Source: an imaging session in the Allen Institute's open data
# A licking neuron in charge of the water spout, in a motor cortex that bursts when idle

For 24 minutes, one neuron in a mouse's motor cortex decided whether the animal got water. Its activity pulled a spout towards the mouth, and it succeeded on 53 of 68 trials. It was a cell that switches on when licking starts, with or without water, and it went on surging long after the spout had arrived.

The tissue around it did something stranger. At rest and in the pauses between licking, the background flashed in brief, synchronous bursts. None came during a bout of licking, but when the spout was in reach, two thirds of them were followed within a fraction of a second by a new bout of licks. After the task the bursts took over, at about one a second.

## The circuit and the experiment

Layer 2/3 of motor cortex is a network of excitatory neurons that excite one another and feed the deeper cells that carry commands out of the cortex. A brain-computer interface tests whether an animal can gain control of one chosen member of this network, the conditioned neuron. In published work with this task, mice raised that cell's activity within tens of trials while most of its neighbours changed little (Daie and colleagues, 2026, bioRxiv preprint).

This mouse was a six-month-old female whose excitatory neurons made the calcium indicator jGCaMP8s. A two-photon microscope imaged primary motor cortex 125 micrometres deep, near the top of layer 2/3, about 19 times a second. The record holds 22 hand-picked cells and one far smoother signal, evidently from a wide patch of tissue. I call this the background. It should mostly reflect neuropil, the mesh of axons and dendrites between cell bodies. Activity is given as a percentage of baseline fluorescence, and the background's contribution has been taken out of the cells' signals unless stated.

A trial began once the conditioned neuron had been quiet for half a second. The spout withdrew, a tone sounded, and a control window of up to 10 seconds opened. Fluorescence above a threshold then moved the spout across 6 mm in about ten steps. A second cue marked its arrival, and a lick released water. The spout then stayed within reach until the next trial, and the mouse often returned to it for short "dry" bouts of licking that released nothing.

Every trial ended with a few seconds of light, straight after a miss or once the mouse had stopped licking for 2 seconds after a reward. The light belonged to a blue-light stimulation protocol, and the record does not say whether it could act on the brain directly or only through the eyes. Rest was recorded before and after the task.

The link between cell and spout was tight. The conditioned neuron's signal alone reproduces the outcome of 67 of the 68 trials. All the measurements below come from this one session in one mouse.

## 1. The conditioned neuron marks the start of licking

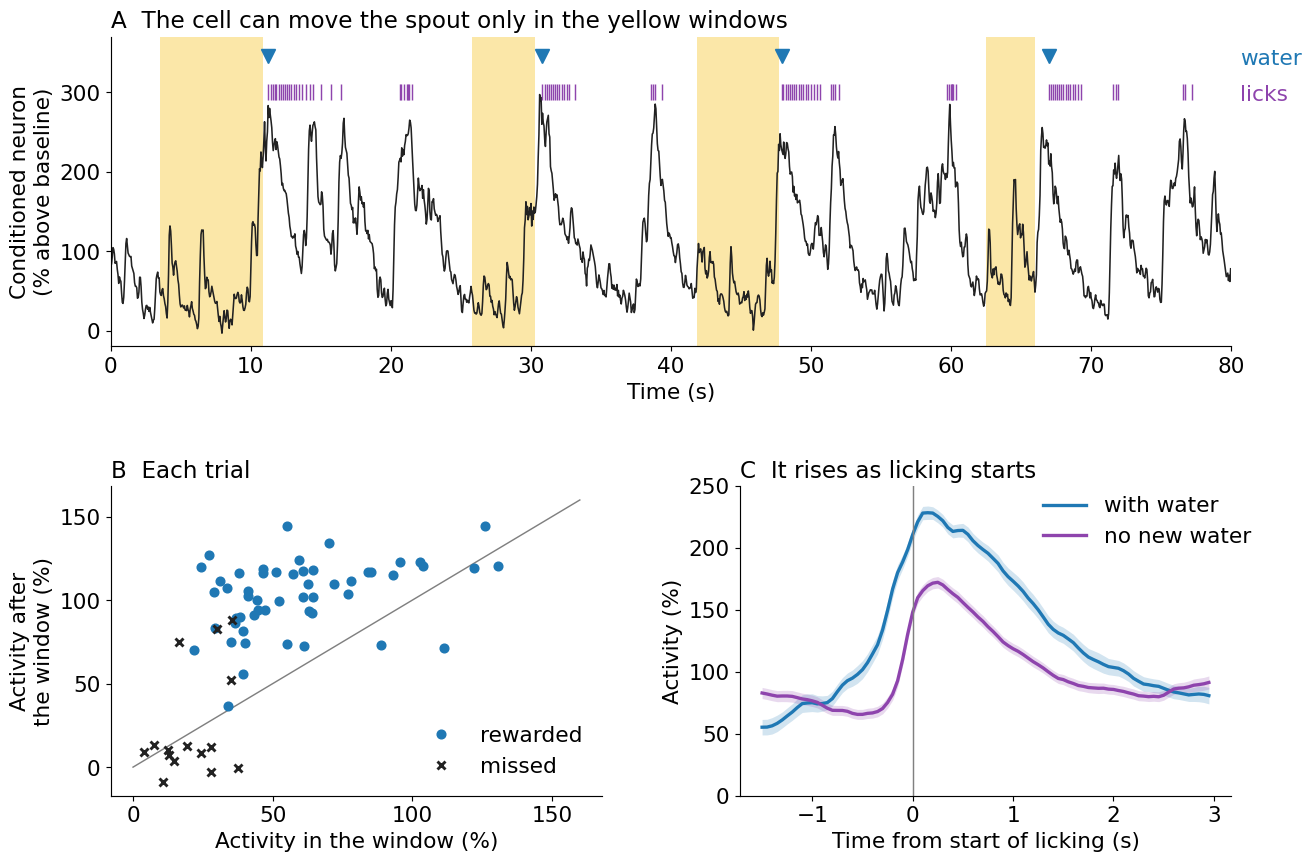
The neuron averaged 39% above baseline inside the control windows and 99% outside them. Of all its signal above the threshold, 91% fell in the 70% of the time when it could not move the spout. The task itself creates most of this contrast, because a window opens only when the cell is quiet and closes soon after it becomes active. The same signal, scrambled in time and put through those rules, gives about 55% against 95%, with 88% falling outside the windows.

More telling is how long the activity lasted. Beyond 4 seconds after the water, with the spout still in reach, the neuron averaged about 100%. After most misses, when the spout had stayed away, it was nearly silent.

Licking accounts for much of this. The neuron rose by more than 30% at the start of 127 of the 152 dry bouts (84%, against 26% at random moments). The median rise was 105%, so fresh water was not needed. The signal was halfway up about 70 ms before the tongue touched the spout, and it peaked a quarter of a second after contact. The tongue takes time to travel, so this lead does not show that the cell precedes the movement. During a long drink the signal fell away while licking continued. The cell marks the opening of a bout more than each lick.

Lick times predicted 42% of the variance of its signal in held-out stretches of the task. Reward times predicted 17%. Brain movement added almost nothing to what licking explained. The lick response was already present in the first five trials, so it was not built up over this session.

Other work has found neurons in the tongue and jaw region of motor cortex that respond during spontaneous licks and small preparatory jaw movements (Mayrhofer and colleagues, 2019, Neuron). This neuron may receive similar input. My guess is that the mouse moved the spout by making, or preparing, mouth movements. The lick sensor sees nothing while the spout is out of reach, so this remains untested. The spout came in spurts, with 47% of its steps in the last second before arrival, but any cell that fires in surges would move it that way.

## 2. The neuron gained little, and success delayed its next turn

Performance improved modestly. Across three blocks of 20 trials, following two opening trials with free water, the mouse earned 15, 16 and 19 rewards. The median time to bring in the spout on successful trials fell from 6.0 to 4.5 seconds. Five straight misses then followed, and with them included there is no trend in trial length.

The improvement need not be learning. Between the first and third blocks the whole field brightened by about 6% while the threshold stayed fixed, enough to supply about two thirds of the extra drive to the spout. With that drift set aside, the neuron's activity in the window rose by about 10 percentage points, within its scatter from trial to trial (p = 0.2). Its activity just before the trial rose by about the same amount, so there is no sign that the cell became better timed. It did give a brief response as the spout withdrew and the tone sounded, 34% against 8% after comparable quiet moments, but that response did not grow.

The previous trial mattered mainly through its aftermath. A success left the spout in reach, and licking often resumed as the light came on. Some 12 seconds after the water the neuron was usually still surging, and it failed the test of quiet needed to start again. The next start was held up after 42 of 51 rewards, but after only 4 of 15 misses. The median wait was 2.7 seconds after a reward, against the minimum of 0.7 seconds after a miss. A reward did not make the next trial more likely to succeed: before the final misses, success rates were 82% after a reward and 90% after a miss.

A cell tied to licking may be an awkward one to condition. The task withdraws the very object that seems to drive it, and then asks it to fire.

## 3. A few cells divide a drink into stages while the background dims

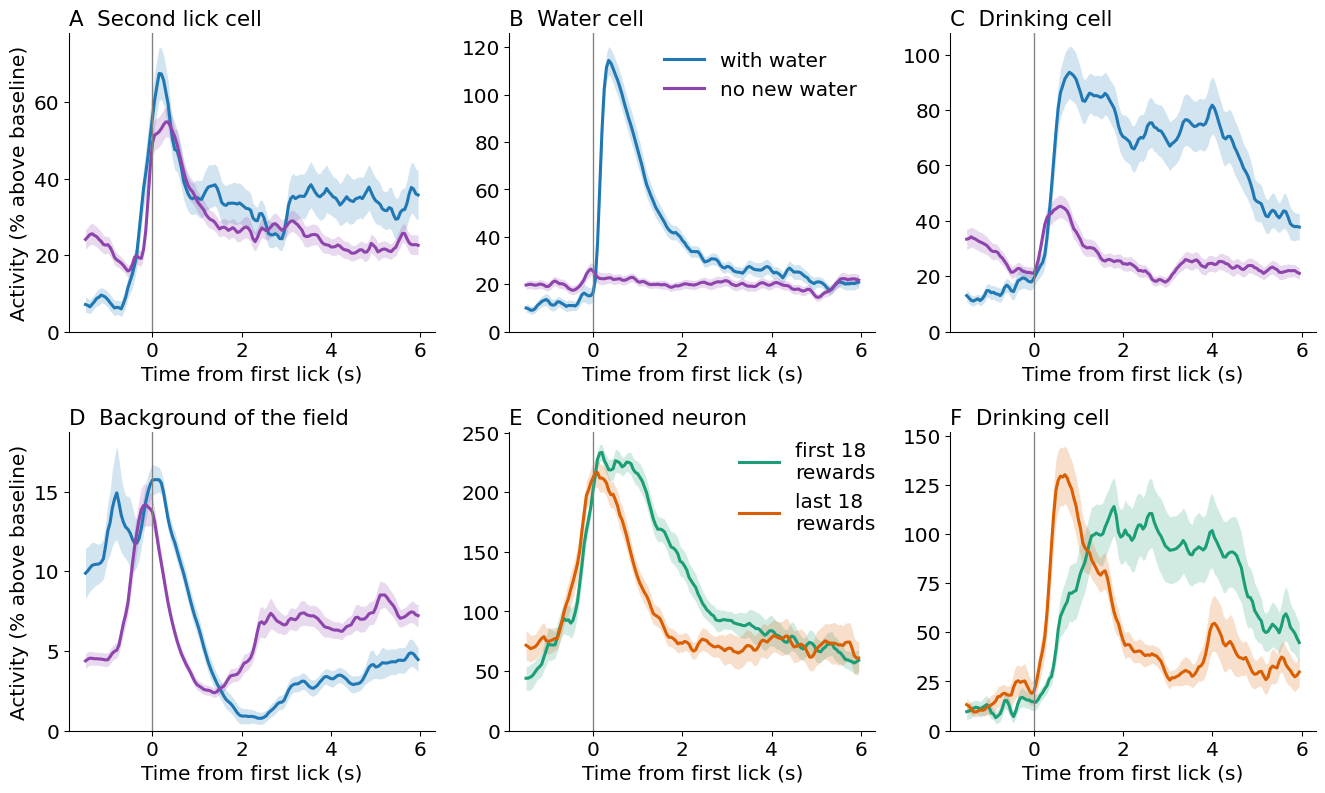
Four cells, including the conditioned neuron, responded strongly around reward, in three stages. First came two lick cells, too close together to put in order. Measured from the lick that released water, the conditioned neuron was halfway to its peak 0.27 seconds beforehand, a lead that the task itself enforces. A second lick cell was halfway up 0.19 seconds before the lick. In dry bouts the two rose almost together.

Next came a water cell, halfway up 0.15 seconds after the lick. It responded to 46 of the 53 rewards, with a mean rise of 83%. Dry bouts raised it by only 2%, and dry bouts of four or more licks by 10%. When the mouse was slow to lick after the spout arrived, this cell waited for the water. It could be reporting the touch or taste of the drop, the click of the valve, or the change in tongue movement that water brings.

A drinking cell reached its halfway point at 0.40 seconds and, on average, stayed above it until nearly 5 seconds. Neurons in one field thus separate starting to lick, finding water and consuming it, although hand-picked cells cannot say how common each kind is. They probably draw on different mixtures of motor and sensory input. Their order does not show that one drives the next.

The background brightened as licking began and then dimmed. From 1 to 4 seconds after reward it was about 7% dimmer than in the busy seconds before reward, and 2 to 3% below its usual level. A briefer dip followed dry bouts, so the dimming does not need water. Of the 18 other cells, 17 dimmed with it after reward, by 5 to 15% in their uncorrected signals. Only three stayed reliably suppressed beyond the background's share, by 5 to 9%. Two others shifted upward by a similar amount, which suggests that errors of correction can be this large. The shared dimming is clear, but inhibition of particular cells is tentative. Drinking here involved strong activity in a few cells against a slightly quieter surround.

## 4. The response to a drink contracts over the session

Between the first and last 18 rewards, the median drinking bout shortened from 4.6 to 2.6 seconds, and the cells changed more than their peaks would suggest. The conditioned neuron reached almost the same height, but its activity 1 to 2 seconds after reward fell from 176% to 95%. The mouse licked just as often over those first two seconds, 13 times both early and late. So the largest change in the conditioned neuron came after the reward, and it was a decrease.

The drinking cell moved its activity forward. Its response in about the first second doubled, from 42% to 93%. Its level at 2 to 4 seconds fell from 98% to 35%, as the number of licks in that span halved. The second lick cell's response faded from 57% to 16%. The water cell showed no reliable change.

Bleaching cannot make one cell's response earlier and larger, and the conditioned neuron's response to dry bouts did not shrink. A drift in focus could contribute to the second lick cell's decline. The likeliest general cause is that the mouse drank differently as its thirst eased, in ways that counting licks does not fully capture.

## 5. The idle cortex produces bursts with a rhythm near 5 Hz

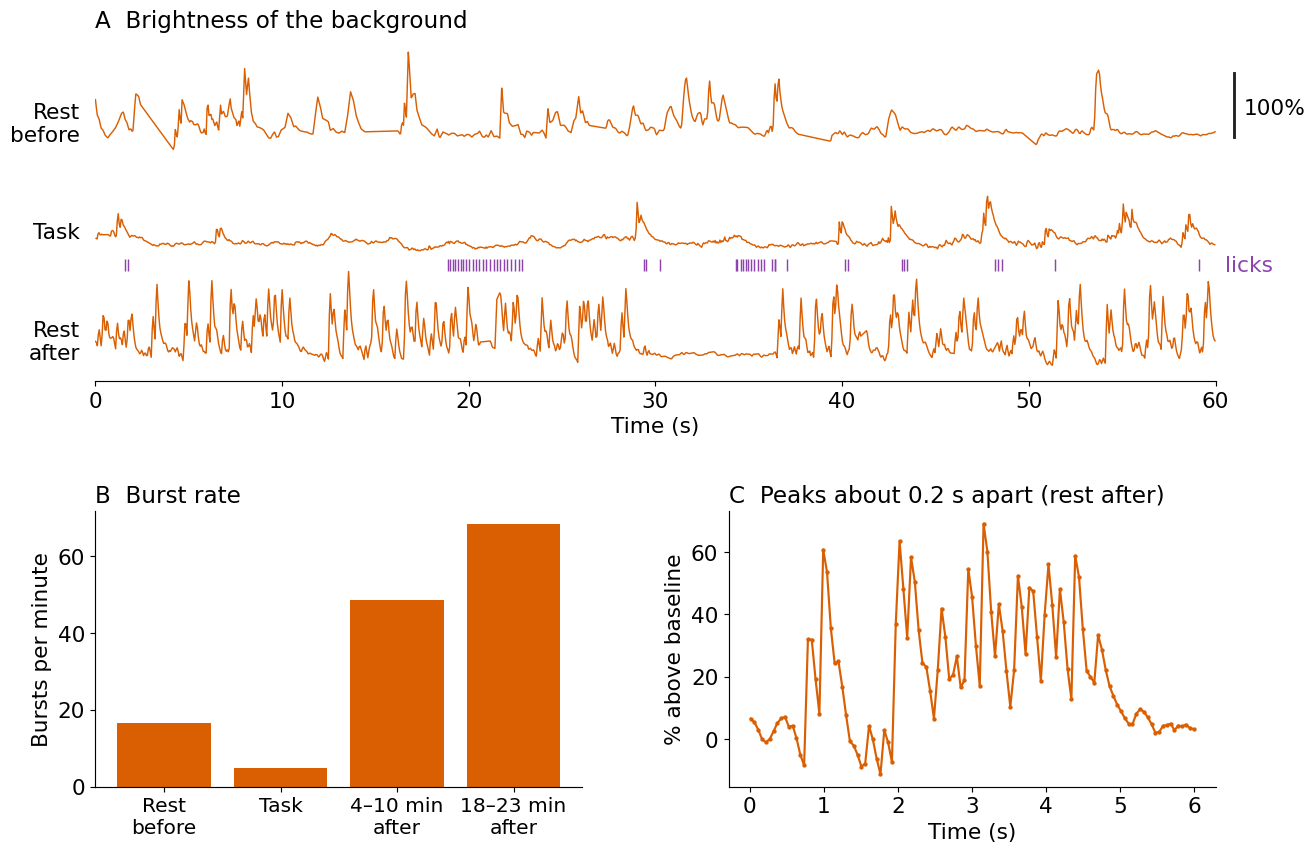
The largest shared signal was a burst, counted here when the background brightened by more than 20% within about 0.3 seconds. The task contained 122 of them, with a median peak of 57%. They appeared in all 22 cells' uncorrected signals. Their size scaled with each cell's resting brightness (correlation 0.82), so much of the signal may come from surrounding neuropil. It does not mean that every cell fired.

Bursts often held several sharp peaks about 0.2 seconds apart, a rhythm near 5 Hz. They were not jolts of the brain. During the task, the image was displaced by about 0.15 micrometres during bursts and 0.2 micrometres at other times.

Their rate differed steeply between task and rest. There were about 16 a minute in the rest before the task and 5 a minute during it. The rate reached 49 a minute in the period 4 to 10 minutes after the task, and 68 a minute after 18 to 23 minutes, when bursts often ran together and the median peak was 87%. The first rest was sampled more coarsely, but at that same sampling the later rates are still 39 and 58. Within the task, not one burst peaked during 296 seconds of licking bouts, where 25 would be expected. None came within 5 seconds after a reward.

Motor cortex is known to show large, slow swings of membrane potential in quiet wakefulness, which movement suppresses (Schiemann and colleagues, 2015, Cell Reports). The bursts may be a strong form of this resting synchrony, perhaps paced by the thalamus, in a mouse growing sated and drowsy. There is a less benign reading. Some mouse lines that express calcium indicators widely have large, brief, epilepsy-like events that can appear mainly in the neuropil (Steinmetz and colleagues, 2017, eNeuro). That report concerned other lines, and only an electrical recording could settle the matter here.

Light could also set a burst off. On 9 of the 68 trials, one peaked 0.24 to 0.31 seconds after the light came on, where chance would give about one. The later rests were labelled as including masking flashes, and a period of blue light lay between them. Their high rates therefore cannot be credited to learning, or to satiety alone.

## 6. Bursts are followed by the lick neuron and by licking

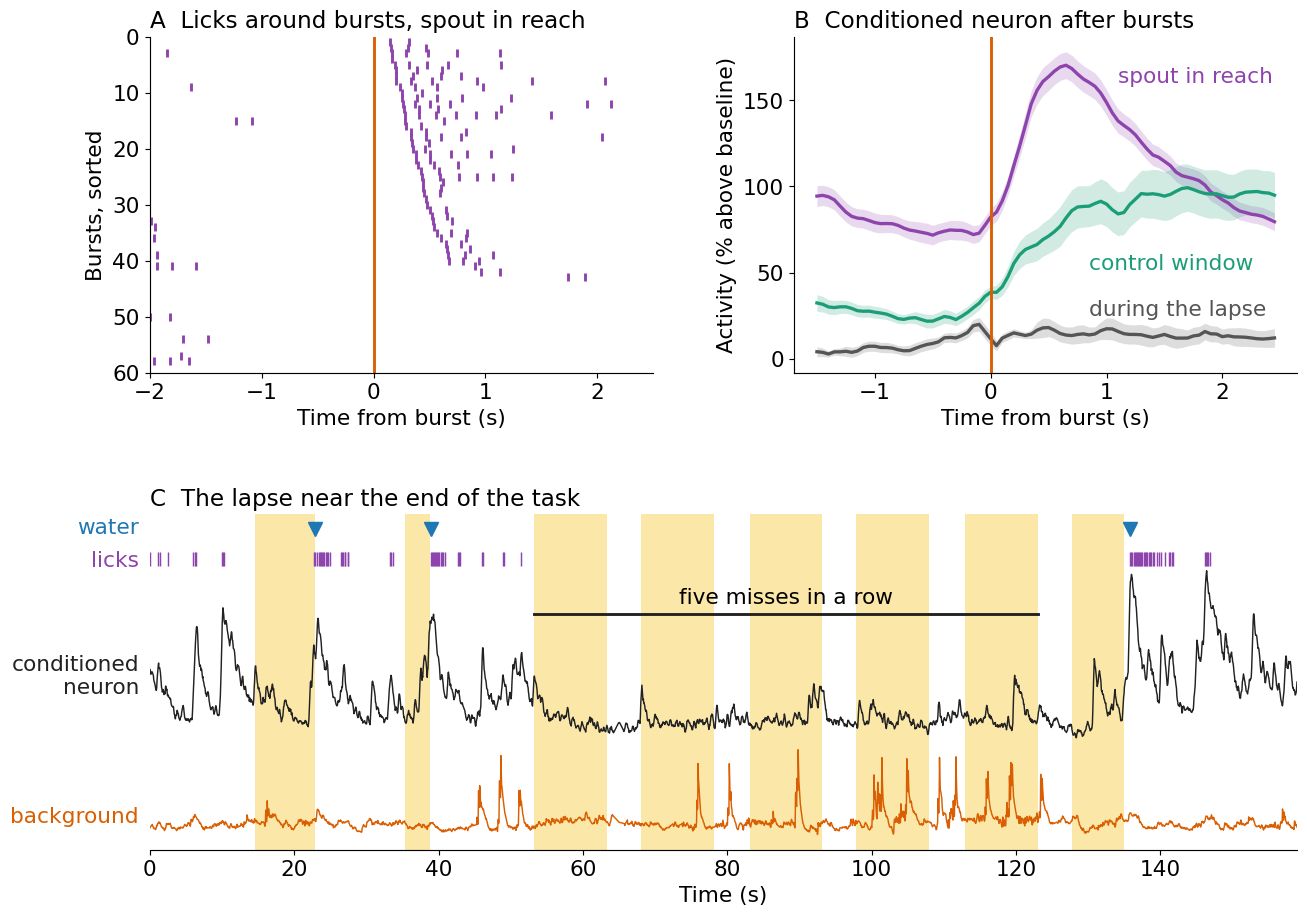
If bursts were simply a sign of idleness, the mouse should have stayed idle after them. Instead, of 59 bursts that came with the spout in reach, 40 were followed within 0.7 seconds by a new bout of licking. Other moments, matched for the time since the last lick and for the light, predict 16. Eleven of these bursts came just after the light switched on, and all eleven were followed by licks, but the rest still preceded licking about three times as often as expected.

The median delay from the burst's peak to tongue contact was 0.36 seconds. The conditioned neuron surged after the burst, peaking about 0.6 seconds later, when the background had largely recovered. Bursts were not necessary for licking, since 112 of the 152 dry bouts began without one.

The same sequence may have earned some water. Before the final misses, 19 of the 37 bursts in control windows (51%) were followed by a rise in the neuron, against 28% of arbitrary moments in those windows. Ten of the 53 spout arrivals came within a second after a burst, where chance would give about five.

The bursts' own fluorescence also leaked into the signal that moved the spout, but it supplied only about 4% of the drive. All background fluctuations together supplied about 15%. The mouse earned its water mainly with the neuron's own activity.

One possibility is that a synchronous volley pushes a circuit that is ready to lick over its threshold, and the resulting movement ends the synchrony. Another is that a brief arousal, or a mouth movement that the sensor misses, produces both the burst and the lick. The timing alone cannot separate them.

## 7. During a lapse, the bursts continued but the neuron stopped following

Near the end, the mouse missed five trials in a row over 75 seconds. The conditioned neuron averaged 8% above baseline, against 45% in earlier control windows and 29% in those that ended in a miss. Bursts tripled, from 4.6 to about 14 a minute, and were at least as large as before. Yet only 1 of the 18 was followed by a rise in the neuron, compared with half of those in earlier control windows and 3 of 8 in earlier misses. A burst is therefore not enough to recruit this cell. The contrast also argues against its usual delayed surge being leaked background light.

The rise in bursts trailed the lapse. Three came just beforehand, but then none for its first 23 seconds. Nor did the ten earlier misses contain extra bursts: they had 4.2 a minute, against 6.4 in successful windows. And the cell had not slipped out of focus. On the very last trial it brought the spout in, helped by a lowered threshold, and gave a full response as licking began.

The simplest reading, from this single episode, is that the mouse stopped trying. The neuron may have lost the input that kept it ready, while the surrounding cortex drifted towards its resting rhythm. Across the session, the best guide to this cell's activity was whether the mouse was about to lick. Whether the surges that earned the water were also attempts to lick remains open.

